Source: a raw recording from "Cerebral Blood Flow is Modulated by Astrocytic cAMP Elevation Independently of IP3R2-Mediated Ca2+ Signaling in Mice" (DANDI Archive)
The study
Astrocytes wrap the brain's blood vessels. The authors ask whether a rise in astrocyte cAMP changes vessel diameter, and whether that needs calcium release through the IP3 receptor type 2. In test mice, cortical astrocytes express bPAC, a bacterial enzyme that makes cAMP under blue light.

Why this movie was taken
It is one of many recordings, from the control group for the bPAC mice; what the controls express instead is not stated. Male C57BL/6j mouse, 11 weeks, ketamine-xylazine anaesthesia; somatosensory cortex from above, one-photon macroscope (560 nm excitation). A red astrocyte calcium indicator brightens as calcium rises; vessels are dark and single cells are not resolved. Left: fluorescence, fixed contrast. Right: smoothed change from the first 14 s (mid-grey none, white brighter, black dimmer; -20% to +20%). A 25 ms blue-light pulse is expected at about 14 s, but its time is not stored and is taken from the study's other recordings. The clip is an excerpt, 0 to 89.4 s, 150 frames 0.6 s apart, each averaging three raw frames (5 per s), so brief events are blurred. Blood volume, movement and bleaching also change brightness; motion and bleaching are uncorrected. Scale not recorded; the view may be rotated or mirrored.

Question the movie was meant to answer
In a control mouse, does cortical astrocyte calcium fluorescence change around a brief blue-light pulse, and if so when and where?

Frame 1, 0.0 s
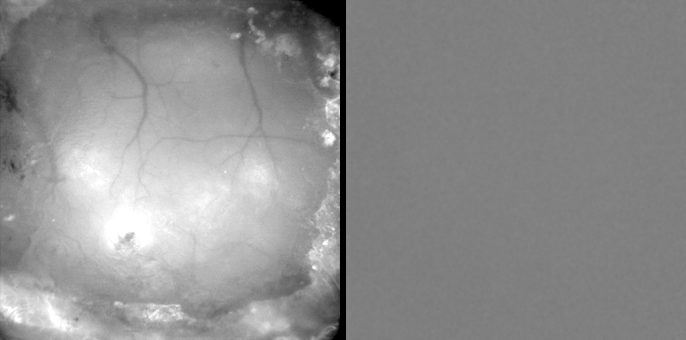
Astrocytes tile this patch of somatosensory cortex and press their endfeet against its vessels, so calcium inside them can influence vessel tone and blood supply. In other work, the main route to a large astrocyte calcium rise is a Gq-coupled receptor, often driven by noradrenaline, producing IP3 that opens IP3 receptor type 2 on the endoplasmic reticulum; ketamine-xylazine is known to quieten this activity. The study asks whether cAMP also engages this store and changes vessel diameter. This control mouse tests what the blue pulse, expected near 14 s, does when the bPAC mice's cAMP rise is presumably missing: any response could come from light itself, heating, spontaneous activity or blood volume.

At the start, the astrocyte population sits close to its own baseline, since the change map is almost uniformly neutral, with no wave or local hotspot. The indicator glows unevenly, strongest in a few diffuse patches, one around a small dark blemish; these probably reflect dense expression near virus injection sites rather than high calcium. Branching pial vessels stand out dark because they lack indicator and haemoglobin absorbs light, and they are unbroken across the window. Each pixel pools many astrocytes and their fine processes, so only coordinated changes will show.

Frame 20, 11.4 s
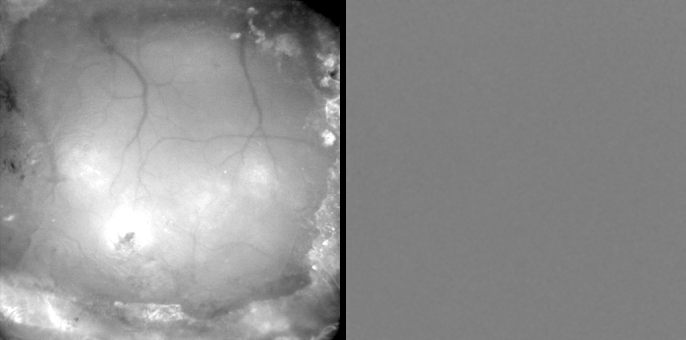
The astrocyte network stays at rest through the last seconds before the expected pulse: averaged over the window the signal holds within about 0.2% of its baseline, with no hotspot or spreading wave, and nothing distinguishes the strongly expressing patches or the tissue beside the pial vessels. This fits an anaesthetised cortex with little noradrenergic drive, where IP3 is probably too low to open many receptor channels together. It does not mean the cells are silent, because small, unsynchronised calcium events in fine processes would average out within each pixel. The map is also referenced to these same 14 s, so it could not show a calcium level that was steadily high.

The vessels keep the same course and show no obvious change in width, and no vessel-shaped pattern is visible in the map, so movement and blood volume are contributing little. A very slow loss is already under way, though: the middle of the window dims by roughly 0.02% per second relative to the margin, perhaps 0.2% so far, which is what gradual bleaching of the indicator would give. The baseline is therefore stable enough for a calcium rise to stand out, but not free of drift.

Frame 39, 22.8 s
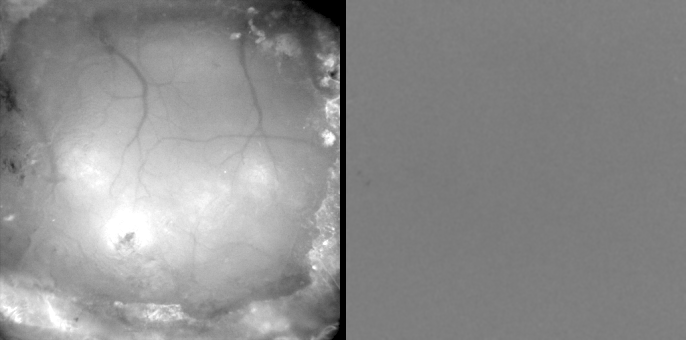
The astrocytes do not answer the expected pulse with a calcium rise. For nearly 9 s after 14 s, the change map shows no brightening, hotspot or wave, in the strongly expressing patches or beside the pial vessels. A bPAC mouse from the same study, imaged the same way, begins to brighten within about 2 s and gains about 30% by 7 s, so a synchronised release of that kind would be unmistakable here. Light or heating alone therefore seems not to trigger one, provided the pulse was delivered: no flash confirms it, though a 25 ms leak would be diluted to near the noise. Blue light also causes no lasting artificial brightening of the indicator, a known risk with R-GECO1-type sensors but not RCaMP (PMC3586699).

Instead the cortex dims slightly and diffusely: the signal holds until about 18 s, slips by roughly 0.5% by 20 s, and then stays there. Bleaching alone should not come as a step, so a small rise in haemoglobin absorption, a small calcium fall or a change in illumination may add to it; the vessels show no clear widening to decide between them. The tiny dark specks at the window margin lie over dark, blemished tissue, so a slight local shift there is likelier than astrocyte signalling.

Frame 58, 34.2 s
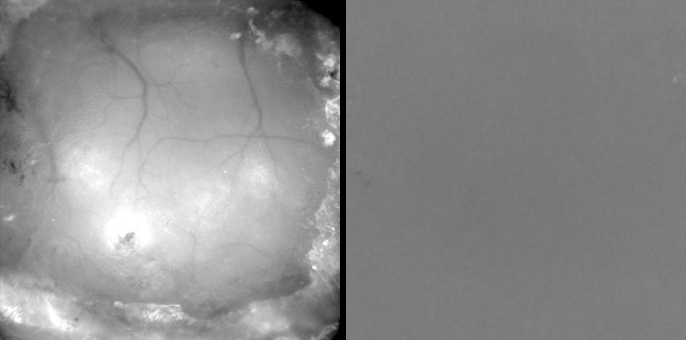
The astrocytes still show no calcium rise, now about 20 s after the expected pulse. No bright patch or travelling wave appears in the strongly expressing tissue or along the pial vessels, which extends the negative result from a fast store release to one delayed by many seconds.

The faint dimming pauses until about 27 s and then resumes, reaching about 0.9% across the window and about 1.4% where it is deepest, around the strongly expressing tissue in the middle. Bleaching probably contributes, since it would be fastest where excitation and indicator are strongest, but it is not a complete explanation: at the rate now seen the window would have lost about 0.6% during the baseline, when it lost almost nothing. A small rise in tissue blood volume, a slow fall in resting calcium or drift in the illumination could supply the rest; the larger vessels keep their width, which argues against a marked dilation. The faint bright speck now at one margin, like the dark ones opposite, lies by high-contrast edge tissue, so a slight local shift is likelier than local astrocyte activity.

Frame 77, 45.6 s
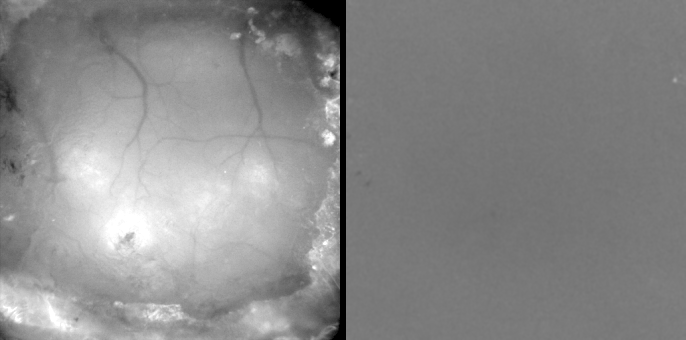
The astrocytes remain without a calcium rise more than 30 s after the expected pulse; no brightening or wave appears in the strongly expressing patches or along the pial vessels. The diffuse dimming deepens steadily to about 1.4% across the window and about 2% where it is deepest, through the middle and lower-middle. The middle is losing signal faster than the margin, at the slow, even rate expected of bleaching, while the margin dims too, which points to an added whole-field cause such as illumination drift or scattered light; blood volume or resting calcium is not excluded.

One local change is new: from about 37 s a tiny spot at the edge of the brightest patch, near the blemish, grows dimmer, and by about 42 s it sits 0.9% below its surroundings and stays so. The tissue just around the patch darkens faintly as well. Its persistence argues against flicker, and the tissue has hardly moved, so displacement is an unlikely cause. The spot lies just beyond the visible end of a fine pial branch, so a small vessel holding a little more blood is perhaps likelier than a calcium fall in a few astrocytes. The larger vessels show no clear change in width.

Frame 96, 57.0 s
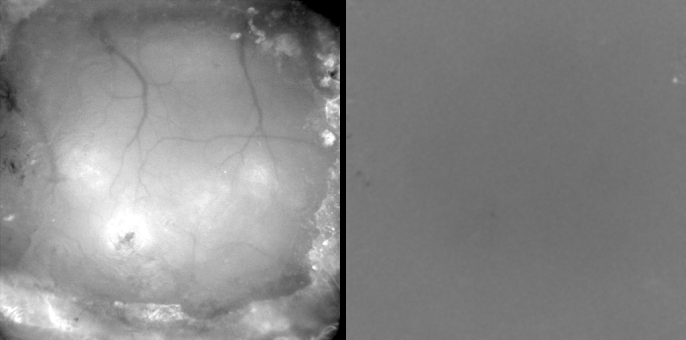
The astrocytes still show no calcium rise 43 s after the expected pulse: no brightening or wave appears in the strongly expressing patches or beside the pial vessels. If any indirect response to the light exists, it is too small or too unsynchronised to emerge from the pooled signal.

The diffuse dimming creeps on to roughly 2%, and remains deepest through the middle and lower-middle of the window and weaker toward its edges. This smooth gradient, with no moving front, would fit bleaching under brighter central excitation. The main pial vessels keep their width, and they dim very slightly less, by about 0.1%, than the tissue beside them. That is the wrong direction for vessels filling with more blood, which should darken them, and suits a loss of light from the indicator-bearing tissue; a slow fall in resting calcium would look the same, and capillary blood could still contribute.

The tiny dim spot beside the brightest patch has now lasted about 20 s without spreading. Such a fixed, confined change is more likely a fine vessel than calcium signalling passing between astrocytes.

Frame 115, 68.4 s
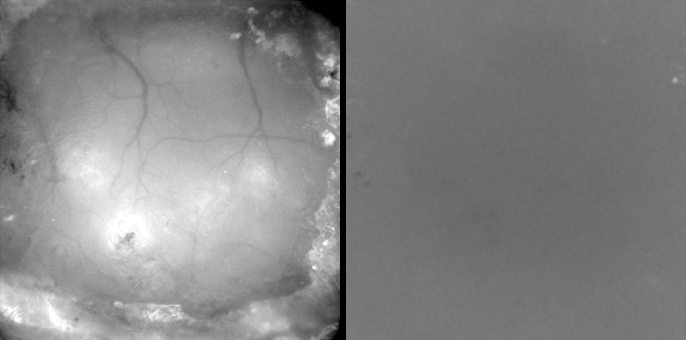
The astrocytes stay without a visible calcium rise, now about 54 s after the expected pulse; no patch brightens and no wave crosses the strongly expressing tissue or follows the pial vessels. This offers no sign of slow, indirect recruitment of the store by light or heating, although scattered events in fine processes would still be averaged away.

The main ongoing change is the diffuse dimming, which reaches roughly 2.5% across the window and over 3% through the middle and lower-middle. It has run at nearly 0.05% per second since about 20 s without reversing, as a passing rise in blood volume might. About half is shared with the margin; the rest is extra loss in the middle, continuing at much the rate it had before the expected pulse. That second part is best explained by bleaching, while the shared part could be illumination drift, scattered light or a sustained change in blood or resting calcium. Drift like this has to be allowed for when judging small, slow changes in the bPAC mice.

The tiny dim spot persists in place, and the larger vessels show no clear change in width.

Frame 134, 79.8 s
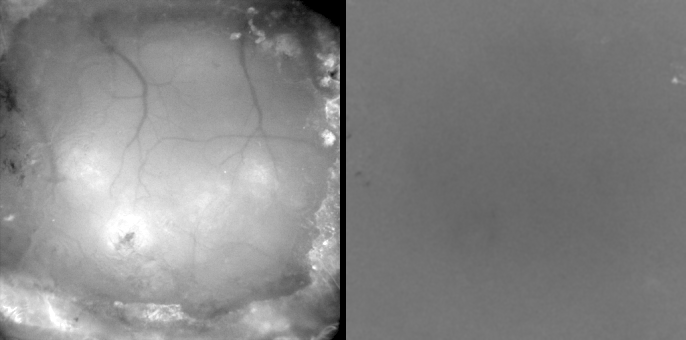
The astrocytes show no coordinated calcium rise through about 66 s after the expected pulse: no patch brightens and no wave moves through the strongly expressing tissue or along the pial vessels. With no sign of store release, the anaesthetised network appears to remain near rest, although small events in separate processes would still be lost in the pooled signal.

The diffuse dimming runs on to about 3% across the window and then, from about 74 s, nearly levels off; it is deepest through the middle and lower-middle. Bleaching under steady light should not stop so abruptly, so the halt must come from another influence on the whole field, such as illumination, blood volume or resting calcium. The middle still loses a little relative to the margin, as bleaching would predict. The dim spot beside the brightest patch now sits in a darker area over the patch itself, about 0.2-0.3% below nearby tissue. This fainter dimming follows the bright tissue and has no travelling edge, so it does not look like a signal spreading from the spot. The larger vessels keep their course, with no clear widening or narrowing.

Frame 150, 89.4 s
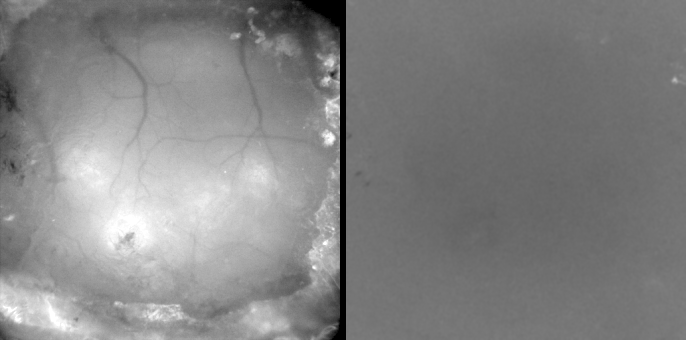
The astrocytes finish the recording without a coordinated calcium rise, about 75 s after the expected pulse: no patch brightens and no wave crosses the tissue or follows the pial vessels. The diffuse dimming barely deepens, ending near 3% across the window and 3.5% through the middle, and does not recover.

The strongly expressing tissue has dimmed more than its surroundings, reaching about 4% around the brightest patch, and over the window the fractional loss closely follows how brightly the tissue glows. This suits bleaching: where the indicator supplies more of the total light, with less stable background to dilute the loss, the fractional drop is larger. A small fall in resting calcium would give the same pattern. A dilation of the main vessels is unlikely to contribute, because the pial trunks keep their width to within about 2% and end very slightly lighter, not darker, relative to their surroundings.

In this control, then, light alone evoked no visible astrocyte response, assuming the pulse was delivered. Small, unsynchronised events and diameter changes in the finest vessels remain untested.

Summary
Cortical astrocytes surround blood vessels with endfeet, and in other work large calcium rises in them mostly come from Gq-coupled receptors, IP3 and IP3 receptor type 2 on the endoplasmic reticulum. This control tests what blue light does when the bPAC-driven cAMP rise is presumably absent. From 0 to 14 s the astrocyte population stayed at its baseline, with no wave or hotspot. After the pulse expected near 14 s, no coordinated calcium rise appeared, either within seconds or by 89.4 s, in the strongly expressing patches or beside pial vessels; a bPAC mouse imaged the same way brightened by about 30% within 7 s. Weak noradrenergic drive under ketamine-xylazine probably helps keep the network this quiet.

Fluorescence instead fell slowly and diffusely. The window average held until about 18 s, slipped by about 0.5% by 20 s, fell on to about 3% by 74 s and then nearly levelled, ending about 3.5% down in the middle. Bleaching probably explains the steady extra loss in the middle, which began before the expected pulse. It does not explain the flat start, the small step or the late halt, which were largely shared with the margin; illumination drift, blood volume or resting calcium could. The main vessels kept their width to within about 2%.

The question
Partly answered. No coordinated astrocyte calcium rise followed the expected pulse anywhere in the cortex: the change map stays neutral to slightly dim at 22.8, 45.6, 68.4 and 89.4 s. The only broad change is the gradual dimming, beginning somewhere between about 14 and 19 s and deepest through the middle and lower-middle of the window. Its apparent start after the pulse is weak evidence for a light response: the middle was already dimming relative to the margin, and three other controls given the same pulse, one of them a recording of this mouse, were dimming before it. The answer remains partial because no frame confirms the pulse, bleaching and blood volume are uncorrected, and one animal's pooled signal would hide small, unsynchronised or very brief events. A small calcium decrease cannot be excluded.

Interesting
1. Strongly expressing tissue loses more of its signal, about 4% around the brightest patch at the end, and the loss follows baseline brightness across the window. Indicator bleaching fits, as would a small fall in resting calcium. I am fairly sure of the pattern, less so of its cause. Varying excitation power, omitting the pulse and expressing a calcium-insensitive red protein would separate these.

2. A tiny spot beside the brightest patch dims from about 37 s, to roughly 0.9% below its surroundings, and stays in place just beyond the visible end of a fine pial branch. It could be a small vessel holding more blood or, less likely, local astrocytes losing calcium; displacement is unlikely because the tissue hardly moves. I am confident it persists, but not of its cause. Two-photon imaging with labelled plasma would help.

3. The main vessels show no slow diameter oscillation (vasomotion), and they dim about 0.1% less than the tissue beside them, the opposite of what filling with blood would do. Anaesthesia may suppress vasomotion, or it may be too small to resolve. Confidence is moderate. Reflectance imaging at a haemoglobin-absorbing wavelength in awake and anaesthetised mice would test this.

